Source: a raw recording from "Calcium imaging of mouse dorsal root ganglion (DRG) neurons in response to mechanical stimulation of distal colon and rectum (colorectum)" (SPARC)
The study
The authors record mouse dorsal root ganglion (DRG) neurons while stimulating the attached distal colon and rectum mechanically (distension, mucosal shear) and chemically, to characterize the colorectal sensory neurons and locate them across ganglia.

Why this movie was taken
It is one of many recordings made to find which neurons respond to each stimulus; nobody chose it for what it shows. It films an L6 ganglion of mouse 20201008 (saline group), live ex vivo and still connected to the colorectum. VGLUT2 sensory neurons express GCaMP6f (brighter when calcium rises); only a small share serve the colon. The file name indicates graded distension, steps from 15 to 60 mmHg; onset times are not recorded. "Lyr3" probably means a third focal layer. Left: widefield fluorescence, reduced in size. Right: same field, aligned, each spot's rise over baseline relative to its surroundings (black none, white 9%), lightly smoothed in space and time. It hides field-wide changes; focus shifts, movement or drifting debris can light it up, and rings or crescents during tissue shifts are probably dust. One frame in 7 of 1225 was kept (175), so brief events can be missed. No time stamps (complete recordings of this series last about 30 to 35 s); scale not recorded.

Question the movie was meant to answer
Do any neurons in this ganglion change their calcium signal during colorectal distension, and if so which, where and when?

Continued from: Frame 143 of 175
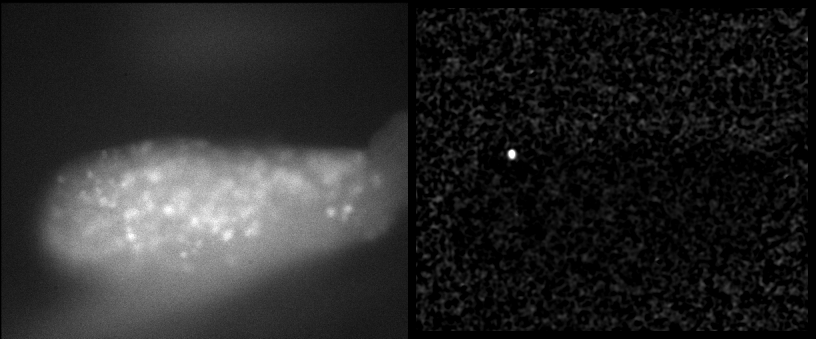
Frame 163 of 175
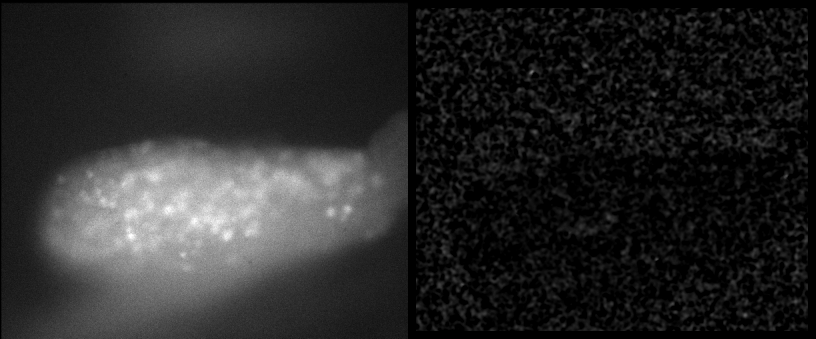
The neuron near the upper margin appears to fire one more burst, then stops or nearly stops, letting calcium return to baseline. Its spot fades over probably 1.2 s to a faint remnant, jumps back to the map's ceiling within about three kept frames, then fades over another 1.5 to 2 s until nothing stands out. A quick rise followed by slower decay suits spike-driven calcium entry and clearance, and the ganglion holds still throughout, so movement does not explain it. The tiny soma faintly visible at the start is no longer discernible, while nearby somata remain visible, so a general loss of focus is unlikely.

The repeated refilling makes separate bursts, probably about 2.5 s apart, a better description than the continued firing I proposed earlier. This burst comes 4 s or more after the ganglion shifted back. A cell driven only by the highest pressure should have fallen silent well before then, so after-discharge of a stretched afferent or a spontaneous burster fits better than silencing by falling pressure. A patch lower in the cluster, about where the short-lived candidate flanked the oval earlier, appears briefly during the last burst and only weak traces follow, so it is not a convincing second responder.

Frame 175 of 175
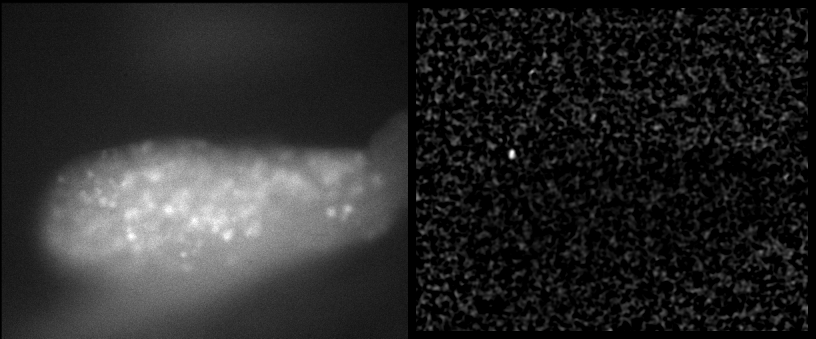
The neuron near the upper margin, toward the broad end, probably starts another burst after a pause. Nothing stands out there for about the first 1.2 s. A faint spot then returns at the same place, strengthens and becomes the brightest rise in the ganglion by the last frame, over probably 1 s. Its local fluorescence is up by about 10%. Renewed spiking that brings in calcium faster than it is cleared fits this. The final step in the map may look exaggerated, because all the speckle is stronger in the last frame, where smoothing probably has fewer frames to average.

The lower row stays quiet and the ganglion does not move, so no mechanical disturbance is driving the rise. A weak off-tissue point also reappears, but it is dust fixed in the light path and was visible earlier while this cell was dark.

My suggestion that firing had stopped now looks premature: it had only paused, for longer than the earlier gaps. This burst begins about 8 s after the ganglion shifted back from its strongest displacement, with no new tug to trigger it. Some of this cell's firing is therefore spontaneous or a long after-effect, even if stretch helped to recruit it earlier.

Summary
This L6 ganglion holds sensory-neuron somata whose spikes open calcium channels and brighten GCaMP6f. Most somata stayed steady. Times are estimates, at about 0.2 s per kept frame.

The ganglion itself revealed the stimulus. It was pulled and held four times, by growing amounts: about frames 8 to 32 (barely detectable), 41 to 64, 74 to 97, and 105 to 129 (roughly 1.5, 8, 14.5 and 21 s to their ends about 5 s later). The last pull was about half a soma diameter or more and left a small offset. Separate recordings at two other focal depths move at similar moments, all three at frames 105 and 130, so these are probably the four distension steps; 5 s steps are used in this preparation [PMC6513768]. A row of somata at the lower cluster edge brightened with a dark oval above it at each onset (8, 40, 72 to 74, 105) and after the last release (131), and the pattern reversed faintly at frames 32 and 65. This is movement, not firing.

One tiny soma near the upper margin, toward the broad end, fired. It flashed from about frame 81 to 97, in the third hold, was dark until about 110, then rose from 111 in the fourth hold. It stayed high past the release, dipped at 136, rebounded to about 20% above rest near 140, burst again around 153, was dark by 163 and rose again from 170.

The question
Yes, at least one neuron changed its calcium signal during what was probably colorectal distension. The upper-margin cell did so in the third and fourth steps (frames 81 to 97 and 111 to 129), was silent in the gap between them, and showed only a brief, weak rise late in the second. It also fired after the final release (to 161, and 170 to 175), while the tissue held still. It keeps its place, rises and falls while the tissue does not move, and flashes at the same tissue position in another focal layer, so it is a cell and not dust. Its link to stretch is suggestive, not proven.

A broad patch in the upper middle (about frames 108 to 137) is probably a second, out-of-focus neuron: recordings at the other two depths show a sharp active cell there. It too was strongest in the fourth step and faded after it, but in those recordings it also fired between steps and after the last.

Weak spots at the broad end rose during the holds. They could be low-threshold afferents or tilting tissue. Pressure was not recorded; cells outside this layer, brief events and field-wide rises could be missed.

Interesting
1. The upper-margin neuron resembles a high-threshold afferent with after-discharge: little at the lower steps, more at the higher ones, and continued bursts afterwards. It could equally be a spontaneous burster. Confidence that it is neuronal: high; that stretch recruits it: low to moderate. Test with recorded pressure, a no-distension baseline, repeated and shuffled steps, and retrograde tracing from the colon.

2. Distension probably tugs the ganglion through its nerve, which lights up soma edges at each onset and can be mistaken for recruitment. Confidence in protocol-locked movement: high; in the route: moderate. Test by recording pressure alongside, adding a calcium-insensitive reference fluorophore, and distending after cutting the nerve.

3. The weak broad-end spots climb and decay over one to two seconds in the holds, slower than the tissue's jumps, and vanish after the last release although the ganglion stays offset. That would suit low-threshold, slowly adapting afferents; shared creep or tilt is the rival. Confidence in firing: low. Test at full frame rate with several focal planes at once.

